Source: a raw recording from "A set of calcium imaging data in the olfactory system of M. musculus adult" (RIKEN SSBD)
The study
In vivo two-photon GCaMP imaging of the adult mouse olfactory system (sensory neuron cell bodies, their axon terminals in glomeruli, and mitral/tufted cells), comparing activity during nasal airflow and during odors at several dilutions.

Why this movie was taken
It is one recording of that collection, apparently one of a series of limonene trials. The mouse is alive and tracheotomized, with artificial sniffing (inferred, one cycle per 0.6 s). GCaMP3, brighter when calcium rises, is in mitral/tufted cells; the signal is inferred to be dendrites in glomeruli. Odor: limonene 1:100 (dilution inferred from the file name). Stimulus times are not recorded; onset near 55 s is inferred from other sampled trials, and odor end is unknown. Both panels show the same 509 x 509 µm field. Left: fluorescence, fixed contrast. Right: dF/F against the mean of 48-53 s; black no change, red +30%, yellow +80%, white +150% or more, blue -25%, cyan -50%. 88 frames, 0.429 s apart, 39.9 to 77.3 s of an 81 s recording; 3-frame running mean, blurred, no motion or bleaching correction. Single sniffs cannot be resolved; fast flicker or banding may be aliasing.

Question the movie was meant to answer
Does calcium signal in this field change around the inferred odor time, and if so where, in which direction and for how long?

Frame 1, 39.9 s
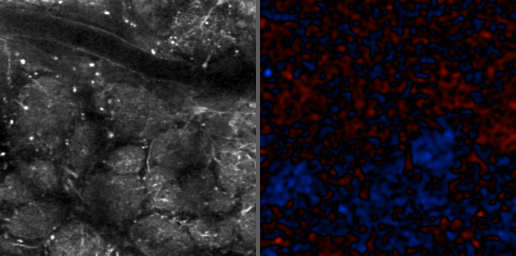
Mitral and tufted cells of the olfactory bulb carry odor information from the nose to the cortex, and this field shows the layer where they receive it. Each rounded patch of fine GCaMP3 texture is probably one glomerulus, filled with the tufts of their apical dendrites; brighter threads are probably individual dendrites, and the dark, branchless band crossing the field is a blood vessel. From other work, sensory neurons expressing the same odorant receptor converge on the same glomeruli and excite these tufts with glutamate, while periglomerular and short-axon cells inhibit or couple them. An odor can therefore raise calcium in some glomeruli and lower it in others. Limonene, expected near 55 s, will test which do which, on top of any drive from artificial sniffing itself.

For now the tufts are in their pre-odor state, and that state is not perfectly flat. Calcium signal is modestly lower than in the 48-53 s reference in one compact glomerulus, in another at the opposite side of the field, and diffusely among their neighbors, and slightly higher around a glomerulus beside the vessel. Because the first dip fits a glomerular outline, it probably reflects fluctuating ongoing or airflow-driven activity, although slow drift or tissue movement could contribute. Elsewhere the fine mottling is mostly noise.

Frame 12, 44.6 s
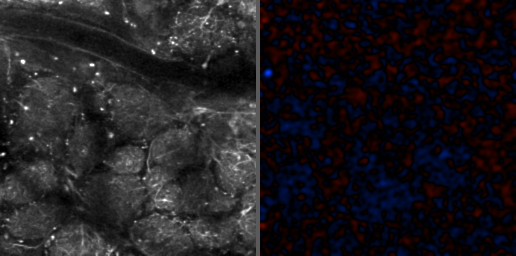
The tufts are still in their pre-odor state, but much of their wavering is shared. The glomerulus that was compactly low at 39.9 s rises to about 3-4% above reference at 40.8 and 42.5 s, with shallow troughs near 41.6 and 43.3 s. The small round glomerulus and the large border glomerulus rise and fall at nearly the same moments, with another small crest near 43.8 s. The edge group across the field dips in the 41.6 s trough too, although it also stays slightly low for longer. Tufts beyond the vessel stay nearly flat. By 44.6 s most are near reference.

A wobble this regular, held in common by some glomeruli and absent from others, suggests a shared rhythmic input rather than slow drift. Its period of about 1.5 s is what a 0.6 s sniff would give when sampled every 0.43 s, so the tufts are probably being driven by airflow. In other work, airflow alone excites sensory axons in about half of all glomeruli (PMC13116878). The true rhythm is faster and probably larger than it looks, because the running mean flattens it. Limonene's effect must exceed this wobble of a few percent to count.

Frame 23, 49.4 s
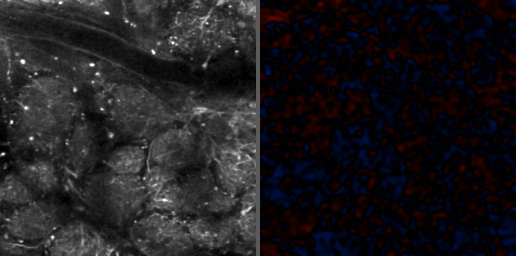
The mitral and tufted cell tufts keep wavering without odor, and the wobble is still shared by a set of glomeruli. The small round glomerulus and several of its neighbors crest near 45.1, 46.8 and 48.1-48.5 s, again about 1.5 s apart, as an aliased 0.6 s sniff would. Tufts beyond the vessel do not take part. On top of this, one glomerulus at the lower edge rises about 6% at 45.5 s and is back near reference by 46.3 s. The compact edge group dips about 6% at 47.6 s, in a trough of the shared beat, and recovers as the others crest at 48.1-48.5 s.

The dip is therefore probably a low point of airflow drive, deepened in this group by less excitation or local inhibition, rather than bleaching. Because each glomerulus rides the beat with its own size and slight timing offset, single frames make the changes look more local than they are. The quiet at 49.4 s is no evidence that input has stopped, because this frame lies inside the reference window. No sustained response precedes the expected limonene onset.

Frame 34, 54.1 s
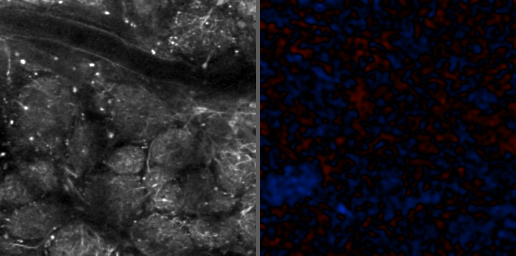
The mitral and tufted cell tufts end the pre-odor period with a shallow, shared dip in calcium rather than a response. After a faint, scattered rise around 50-51.5 s, a small spot in the upper part of the large glomerulus below the small round one brightens at 51.9 s while the neighboring tufts begin to fall. Glomeruli along the lower edge drop about 5% by 52.4 s, and until about 53.6 s the decrease, of a few percent, reaches most of the field.

The dip lasts longer than one trough of the 1.5 s beat, so a brief slackening of shared drive is possible, on top of the rhythm. The field does not shift sideways measurably, but a slight focus change would also reach areas without tufts. By 54.1 s most glomeruli are back near reference, and only the compact edge group that dipped at 47.6 s is clearly low, having fallen about 7% at 53.6 s. Its repeated dips suggest an input or local inhibition of its own, and argue against reading this one as limonene suppression.

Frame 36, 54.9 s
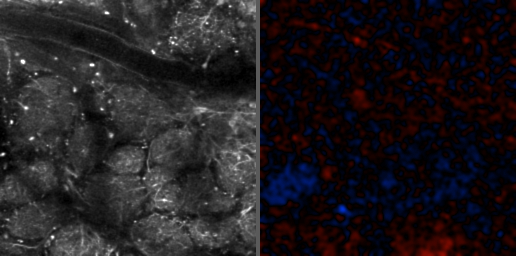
The mitral and tufted cell tufts may be starting to respond to limonene, because calcium rises in the glomeruli along the lower edge while the compact edge group stays low. The rise is faint at 54.5 s and clearest at 54.9 s in part of one glomerulus cut off by the field border, with weaker increases in its neighbors. Fresh sensory input releasing glutamate onto these tufts would explain it. However, the rise is still modest, and this edge also rose briefly at 45.5 s without odor, so persistence must decide. Because the running mean blends neighboring samples, the true start could also be slightly later.

The compact group has now stayed low from 54.1 through 54.9 s, which could reflect continued lack of excitation or local inhibition; its dip began before the inferred odor time. A weaker decrease lingers among the glomeruli above the rising edge. Opposite changes at once make a uniform brightness shift unlikely, though tissue movement remains possible.

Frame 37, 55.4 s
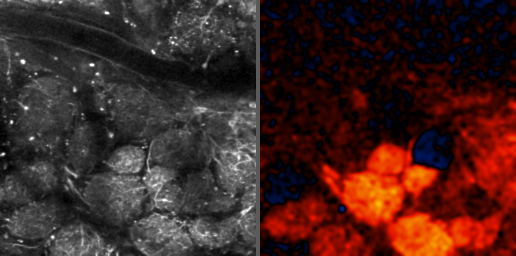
The mitral and tufted cells are now responding, very probably to limonene: within one sample, calcium rises by roughly half in several neighboring glomeruli, far beyond the pre-odor wavering. The border-cut glomerulus that began rising at 54.9 s is among the strongest, so that weak rise was probably the leading edge. The running mean may still understate the jump. Receptors that bind limonene are probably driving sensory terminals to release glutamate onto these tufts. Bright processes beside the largest responding glomerulus also rise, perhaps apical dendrites sharing its activation.

One glomerulus wedged against the active cluster instead falls below reference throughout its outline, with a sharp border that tissue movement would not readily produce. Lateral inhibition through periglomerular or short-axon cells could do this, as could loss of its own ongoing sensory drive. The compact edge group remains weakly low and is fading toward reference, while glomeruli beyond the vessel barely change, so the response is selective.

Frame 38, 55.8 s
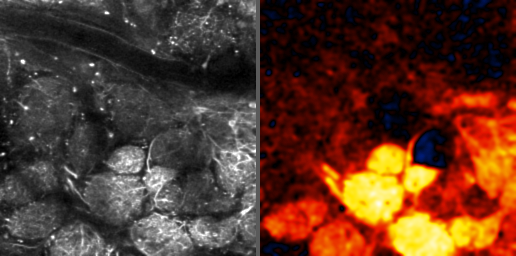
The limonene response is still building: calcium in the strongest tufts has climbed from about half above reference to roughly double or more within one sample. Continued sensory glutamate release, perhaps reinforced by external tufted cells, would explain it, though GCaMP3's lag and the running mean also stretch the rise. The large glomerulus at the border of the field joins strongly, and two lower-edge glomeruli rise more weakly, suggesting graded input, probably from receptors with different limonene sensitivity. Two small glomeruli enclosed by the active ones rise only slightly, so activity is not simply spreading to neighbors. Curved and straight processes beside the active glomeruli brighten too, which fits dendrites carrying the response beyond their tufts.

The suppressed glomerulus stays low where it faces the active cluster, but its far side returns toward reference. Its inhibition or loss of drive may therefore be uneven, although out-of-focus signal from active processes could mask part of it. Glomeruli beyond the vessel remain near reference.

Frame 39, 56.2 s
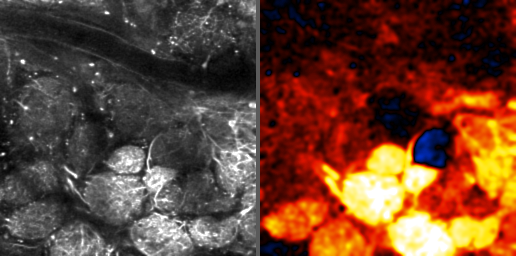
The limonene response is still building. The tufts in the two largest responding glomeruli now reach about 150% above reference in places, where the display clips, so their true peak could be higher. The small round glomerulus beside them gains less than in the previous step, perhaps because its input or GCaMP3 signal is nearing a plateau. The weaker lower-edge glomeruli keep climbing but stay well behind, which supports graded sensory input rather than simple delay, though slower recruitment remains possible. The compact edge group, low just before onset, has also swung to about 12% above reference, so it is weakly raised rather than suppressed.

Suppression deepens in parallel. The glomerulus wedged against the cluster falls further, to about 10% below reference, while the one above it only holds at reference as the tissue around it brightens. Deepening beside brightening neighbors fits lateral inhibition growing with the excited tufts, but loss of ongoing sensory drive would look the same. A faint rise also spreads across other glomeruli and the tissue between them. Out-of-focus dendrites or scattered light probably contribute, so it is weak evidence for recruitment. Tissue beyond the vessel remains mostly near reference.

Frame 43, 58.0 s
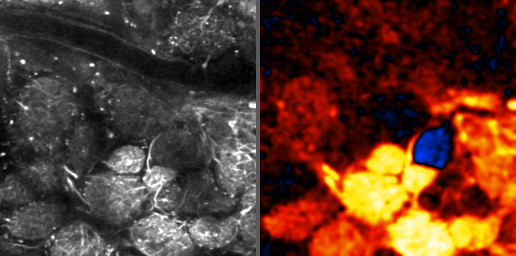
The limonene response has passed its peak and is easing into a slowly declining plateau. The two strongest glomeruli lose their clipped maxima by 57.1 s but still sit at roughly double their reference calcium at 58.0 s, so excitatory drive probably continues at a lower level. Receptor adaptation or presynaptic inhibition of sensory terminals could explain the sag. The size of a response does not predict how fast it sags: the large border glomerulus and one of the weaker lower-edge pair lose about 40% of their peak, while the other weak one falls only about as much as the strong ones. The small enclosed glomeruli drop to about 10% above reference, and the compact edge group returns to it. A large glomerulus farther from the cluster keeps a mild rise within its own outline while the haze around it fades, so it was probably recruited weakly after all.

The suppressed glomerulus instead deepens and fills in on its far side, leveling off near 15% below reference by about 57.5 s. That weakens my idea that its inhibition simply tracks the excited tufts. Lost excitatory drive becomes more plausible, since in other work suppressed mitral/tufted calcium is nearly always accompanied by reduced glutamate input (PMC8059884). Less masking by out-of-focus signal could also contribute.

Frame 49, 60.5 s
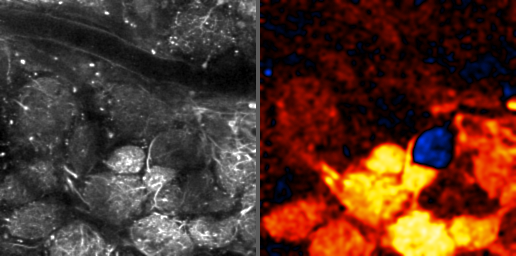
The limonene response is now a slowly sagging plateau, with each glomerulus following its own time course. The lower-edge glomerulus at the center of the active cluster stays near double its reference calcium. The large one above it slips steadily, to about 75% above reference, and the large glomerulus at the field border settles near 40%. The long processes above that border glomerulus fade even more, perhaps because dendrites outside the tufts clear calcium faster or lose active propagation as the drive weakens.

Meanwhile, the weaker pair farther along the lower edge hold steady or recover slightly. Receptor adaptation, presynaptic inhibition or local circuits probably differ between glomeruli; uniform bleaching would not produce this divergence. The small round glomerulus also rides up and down by several percent, with crests near 58.8 and 60.5 s, so the airflow-like beat seen before odor now probably carries pulses of odor input.

The suppressed glomerulus stays low with almost no recovery, now for about five seconds. Sustained inhibition or lost ongoing drive both fit. Lasting excitation suggests that limonene is still reaching the receptors, although its end time is unknown.

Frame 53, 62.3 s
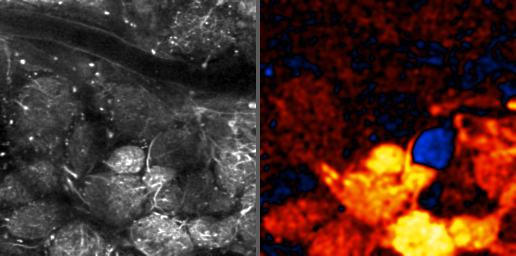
The limonene plateau keeps sagging, and the glomeruli are separating further by how well they hold their drive. The large glomerulus above the strongest one slips from about 75% above reference to just under 60%, fading patchily across its tufts, while the small round glomerulus touching it and the strongest lower-edge one change by less than 10%. Neighbors this close probably share odor and airflow, so receptor adaptation, presynaptic inhibition or dendritic feedback likely differs between them. The small round one crests again at 61.8 s, keeping the 1.5 s beat.

The weaker pair along the lower edge now also declines, so the slight recovery I noted earlier was brief. The mild rise in the large distant glomerulus fades too.

As excitation wanes, weak decreases emerge: the compact edge group above the weaker pair wavers just below reference, and part of a small enclosed glomerulus falls below it by 62.3 s. Inhibition may be unmasked, or scattered light from active neighbors may be receding. The strongly suppressed glomerulus still shows no clear recovery, some seven seconds after its fall.

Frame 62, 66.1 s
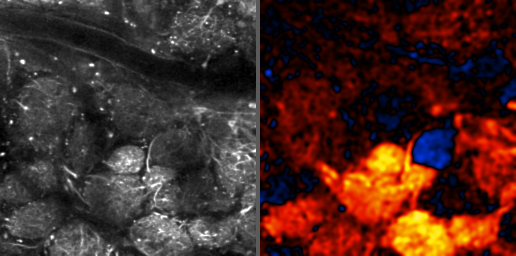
The limonene response keeps waning, and the tufts that had held their drive best now give way too. The strongest lower-edge glomerulus slips from about 90% to just over 60% above reference, the small round one falls less, and the companion beside the strongest reaches roughly half. Their hold was therefore a slower decline, which fits receptor adaptation or presynaptic inhibition acting at different rates. No abrupt drop marks an odor end. GCaMP3 usually decays within seconds, so excitation this late after onset probably still reflects ongoing input, from limonene or lingering odor.

The decline carries the same 1.5 s beat. At the 64.8 s crest the small round glomerulus and the weaker pair rise, the weak decreases I suggested were unmasked inhibition nearly vanish, and the suppressed glomerulus shallows slightly, only to be low again by 65.7 s. Shared rhythmic drive explains these changes better than recovery or unmasked inhibition.

Beyond the vessel, the glomerulus of bright dendrites does something different: its calcium climbs steadily from about 4% above reference to about 10% between 62.7 and 65.2 s and stays there. A rise without the beat, starting some seven seconds into the response, suggests slow, weak recruitment by limonene, although slow change in focus could add to it.

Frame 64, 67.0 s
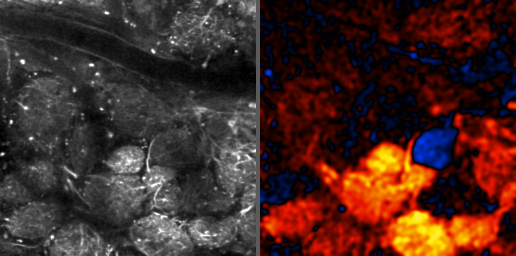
The limonene response barely changes over this second. The strongest lower-edge glomerulus and the small round one flicker slightly but stay well above reference, and the tufts beyond the vessel hold their rise of about 8-9%, so it is not a passing fluctuation. With no collapse in excitation about twelve seconds after onset, the active tufts are probably still being driven, by limonene or lingering odor.

The suppressed glomerulus also stays low, filled to its edges. A narrow strip leading from its far corner is low too, perhaps an apical dendrite of the same cells. If so, their reduced activity extends beyond the tuft, which either sustained inhibition or lost sensory drive could cause. The curved process along its opposite edge remains raised, probably because it belongs to an excited neighboring glomerulus. Such sharp, lasting contrast between touching structures fits separate synaptic inputs better than a focus shift.

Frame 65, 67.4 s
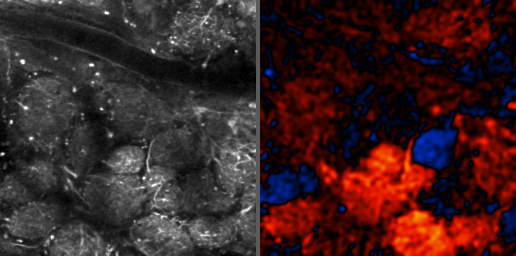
The limonene-driven tufts abruptly lose about half of their excitation, after more than ten seconds of slow decline. Within one sample, the strongest lower-edge glomerulus and the small round one fall from about 60-70% above reference to 30-40%. Their active neighbors, including the large border glomerulus, drop by a similar fraction. A fall this synchronous suggests that their shared sensory input has dropped, perhaps because limonene ended, rather than adaptation running at separate rates. It is also several times larger than the sniff-like beat on the plateau, so a trough of that beat would not explain it.

At the same time, the compact edge group above the weaker pair, which dipped before odor, falls about 7% below reference, as does a patch of tissue at the border beside the active row. They may be losing ongoing drive or being inhibited after the odor.

The suppressed glomerulus does not deepen and even shallows slightly, and the tufts beyond the vessel keep their small rise. That argues against a uniform brightness loss. If the odor has stopped, the suppression outlasts it so far.

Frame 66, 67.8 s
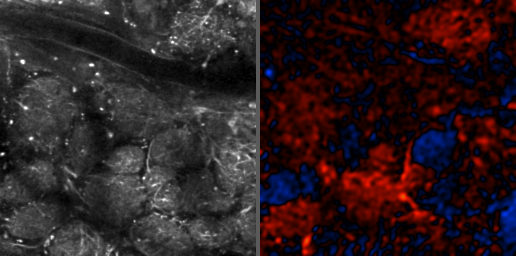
The limonene-driven tufts keep losing calcium for a second sample. The strongest lower-edge glomerulus falls from about a third above reference to near it across most of its tufts, and its companion reaches reference. The small round glomerulus is only weakly raised, and the large border glomerulus breaks into faint patches. This supports a drop in shared sensory input, probably limonene ending, although the running mean could spread one sharp step over several samples.

The large glomerulus above the strongest one keeps a modest rise, and so does one of the weaker pair, so decay does not simply follow response size; residual drive or slower calcium clearance could differ. The curved process and another at the glomerular junction also stay raised, which weakens my suggestion that dendrites outside tufts clear faster.

The suppressed glomerulus shallows from about 14% to 8% below reference, most clearly along its lower side, perhaps the start of recovery. Tissue at the border instead deepens, while tufts beyond the vessel stay slightly raised, arguing against uniform dimming.

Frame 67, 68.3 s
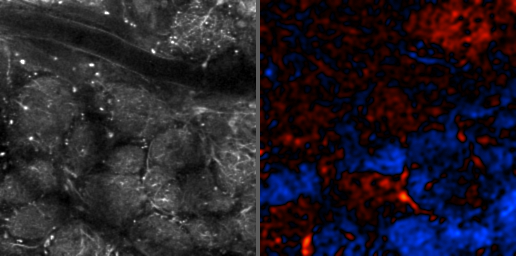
The limonene-excited tufts now overshoot their recovery and fall below their pre-odor calcium. The small round glomerulus drops from weakly raised to about 14% below reference throughout its outline, and the strongest lower-edge glomerulus and its companion reach about 16% below. The large border glomerulus turns patchily low, and the compact edge group sinks to about 9% below. Slow calcium clearance would only return tufts toward reference, so an undershoot implies drive below the pre-odor level: probably post-odor inhibition, or adapted sensory neurons that no longer respond to airflow. A fall that continues past reference for a third sample supports limonene ending near 67 s.

The large glomerulus touching the small round one keeps a weak rise, and the process at the glomerular junction stays strongly raised, so some dendrites are still driven or clear calcium slowly.

The suppressed glomerulus shallows further but no longer stands out from its dimming neighbors. The tufts beyond the vessel hold their rise of about 11%, so uniform dimming is unlikely, though a local focus shift could contribute.

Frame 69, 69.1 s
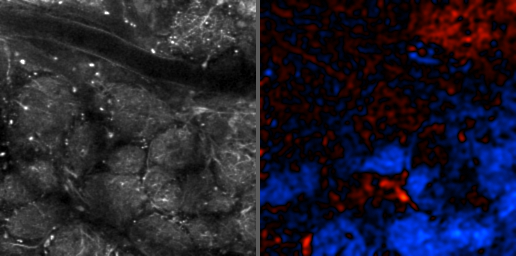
The tufts that limonene excited most sink further below their pre-odor calcium, while the glomerulus suppressed since odor onset recovers. The strongest lower-edge glomerulus and its companion are now a little over 20% below reference, and the border glomerulus goes from patchily low to low through most of its outline. Across the curved process from the small round glomerulus, which stays low, the suppressed one returns to reference by 69.1 s, with a faint rise within it, some 14 seconds after its fall.

That recovery suggests its inhibition has lifted, or its ongoing sensory drive has returned, once limonene probably ended. If airflow drive is back there, the undershoot more likely reflects adapted limonene-sensitive receptors or local inhibition than a general loss of airflow drive.

The residual rise in the large glomerulus below shrinks toward the junctional process, which remains bright. The curved process falls slightly below reference, so its longer hold was probably just delayed decay. In the weaker lower-edge pair, one glomerulus sinks to about 12% below reference while the other stops near it, so the undershoot is selective too.

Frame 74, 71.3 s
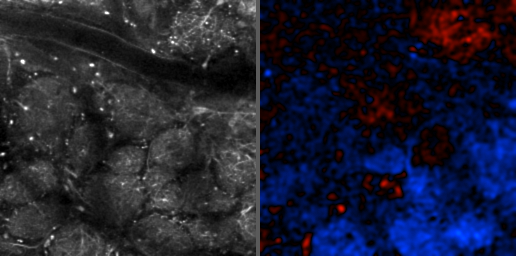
The tufts that limonene had excited remain below their pre-odor calcium, so the undershoot is a lasting state, now about three seconds old. The strongest lower-edge glomerulus and its companion stay about 20% below reference, while the small round glomerulus begins to shallow by 70.9 s. The undershoot is not simply a mirror of the excitation: the large glomerulus, among the strongest responders, only returns to reference, and it hardly shared the pre-odor beat, whereas the glomeruli now low did. Adapted sensory neurons that have lost their airflow drive would explain this pattern well, though local inhibition remains possible.

The formerly suppressed glomerulus wavers near reference, then rises slightly above it throughout its outline at 70.9 s and largely holds at 71.3 s. This could be a weak rebound as inhibition lifts or airflow drive returns, but it is no larger than pre-odor wavering.

Beyond the vessel, the glomerulus of bright dendrites keeps its rise of about 8-10%. It began before the excitation collapsed, so post-odor disinhibition would not explain its start; slow, weak limonene recruitment fits better. A faint decrease spreads elsewhere. Sideways movement is far too small to matter, but a focus change cannot be excluded.

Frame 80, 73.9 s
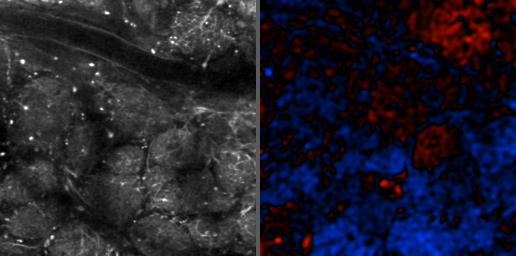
The formerly suppressed glomerulus now waxes and wanes as a unit, consistent with its pre-odor drive having returned. Its tufts rise about 6% at 72.1-72.6 s, sink almost to reference by 73.4 s, and rise again at 73.9 s. With the 70.9 s rise, the peaks are about 1.5 s apart, the same beat it had before odor and the one expected if a 0.6 s sniff is sampled every 0.43 s. Airflow drive is therefore a plausible source, and this fits better than the single rebound I suggested.

The small round and border glomeruli rise and fall in step with it, but by only a few percent and from well below reference, as if airflow still reaches them weakly. Their undershoot is slowly easing, and that of the strongest glomerulus's companion halves. Adapted receptors or local inhibition could be recovering over several seconds. The rise beyond the vessel persists. The small spots at the glomerular junction barely change. The field has shifted sideways by less than a micrometer, too little to produce them, so residual dendritic calcium or a slight focus change remains possible.

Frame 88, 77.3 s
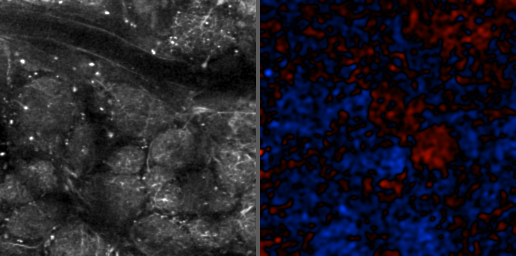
The limonene-excited glomeruli are returning toward their pre-odor calcium, but recovery is incomplete about nine seconds after the undershoot began. The lower-edge tufts stay low until about 76 s, then become patchy and shallower; the companion is back at reference by 77.3 s, while the strongest one and the small round glomerulus are still about 10% below. This gradual relief fits receptors recovering from adaptation or local inhibition wearing off. The rise beyond the vessel has also halved, to about 5%.

The formerly suppressed glomerulus keeps wavering: it weakens at 74.7 s, rises around 75.2-75.6 s, reaches reference near 76.4 s and is clearly raised again by 77.3 s. The roughly 1.5 s spacing still supports aliased airflow drive. The compact edge group that dipped before odor has stayed about 7-13% below reference since the odor probably ended, deepening at 75.2-76.0 s, and recovers only by 77.3 s. It therefore seems to share the undershoot, despite having been excited only briefly and weakly.

Overall, selected tufts stayed excited for about 12 s and then mostly undershot, while one neighbor was suppressed for about 14 s. These patterns fit limonene, although its actual timing was not recorded.

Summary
Mitral and tufted cells receive odor input through dendritic tufts in glomeruli, where sensory axons excite them and local interneurons can inhibit them. Before odor (39.9-54 s), calcium in a particular set of glomeruli wavered by a few percent with a largely shared 1.5 s beat, as expected if 0.6 s airflow sniffs drive them and slow sampling aliases the rhythm. At 54.9 s calcium began rising, and by 55.4 s several neighboring glomeruli had jumped by about half while one wedged against them fell. The strongest reached about 150% above reference in places at 56.2 s, where the display clips, then declined at differing rates for about ten seconds. From 67.4 s they lost their excitation together, probably because limonene ended, and by 68.3 s most had sunk below their pre-odor level, later reaching about 20% below. They were still recovering at 77.3 s. The suppressed glomerulus, about 15% below reference during the response, returned to reference by 69.1 s and then resumed its beat at or above it. Sensory excitation with adaptation, lost airflow drive and local inhibition probably explain the sequence, although none was measured separately.

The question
The movie answers largely yes, though limonene's timing is inferred. Calcium rises in a cluster of glomeruli on one side of the vessel, with a weaker pair farther along the edge (55.4, 62.3 s). These increases last about 12 s, then in most glomeruli become an undershoot lasting about nine seconds, incompletely recovered at 77.3 s. One enclosed glomerulus decreases for about 14 s (55.4, 62.3 and 67.8 s). The small edge group is briefly raised by about 12% (56.2 s) and then low by 7-13% from 67.4 to 76 s; it also dips before odor. Beyond the vessel, one glomerulus rises slowly, from about 4% to 10% between 62.7 and 65.2 s, and is fading at 77.3 s. Two other limonene trials of the same field show the same excited, suppressed and undershooting glomeruli with onset and offset within about half a second, so these changes are reproducible.

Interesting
1. The glomerulus that limonene suppresses beats every 1.5 s before odor (40.8, 42.5 s), beats about half as strongly during it, and beats fully again afterward (72.1, 73.9 s), in all three trials. Odor may silence airflow-driven activity there. In other work, airflow alone excites sensory axons in about half of glomeruli (PMC13116878), and suppressed mitral/tufted calcium usually accompanies reduced glutamate input (PMC8059884). The suppression is convincing; the airflow link is likely but rests on an inferred sniff rate. Faster imaging with recorded airflow, including pauses, would test it, and imaging sensory terminals would separate lost input from inhibition.

2. Excited glomeruli that shared the pre-odor beat undershoot afterward (69.1 s), while the large one and one of the weak pair, which hardly beat, only return to about reference. Losing airflow drive through adaptation would explain why only they have something to lose. I am fairly sure of the pattern, not the cause. Imaging terminals and tufts together, with local GABA-B block and varied odor duration, would help.

3. The glomerulus of bright dendrites beyond the vessel rises late, during the response and not after it, and stays slightly raised at 77.3 s. The other two trials repeat the delayed rise, in one of them larger and earlier, and measured sideways drift is too small to cause it. Slow, weak recruitment by limonene is my best guess. Repeated trials with clean-air controls and several concentrations would decide.

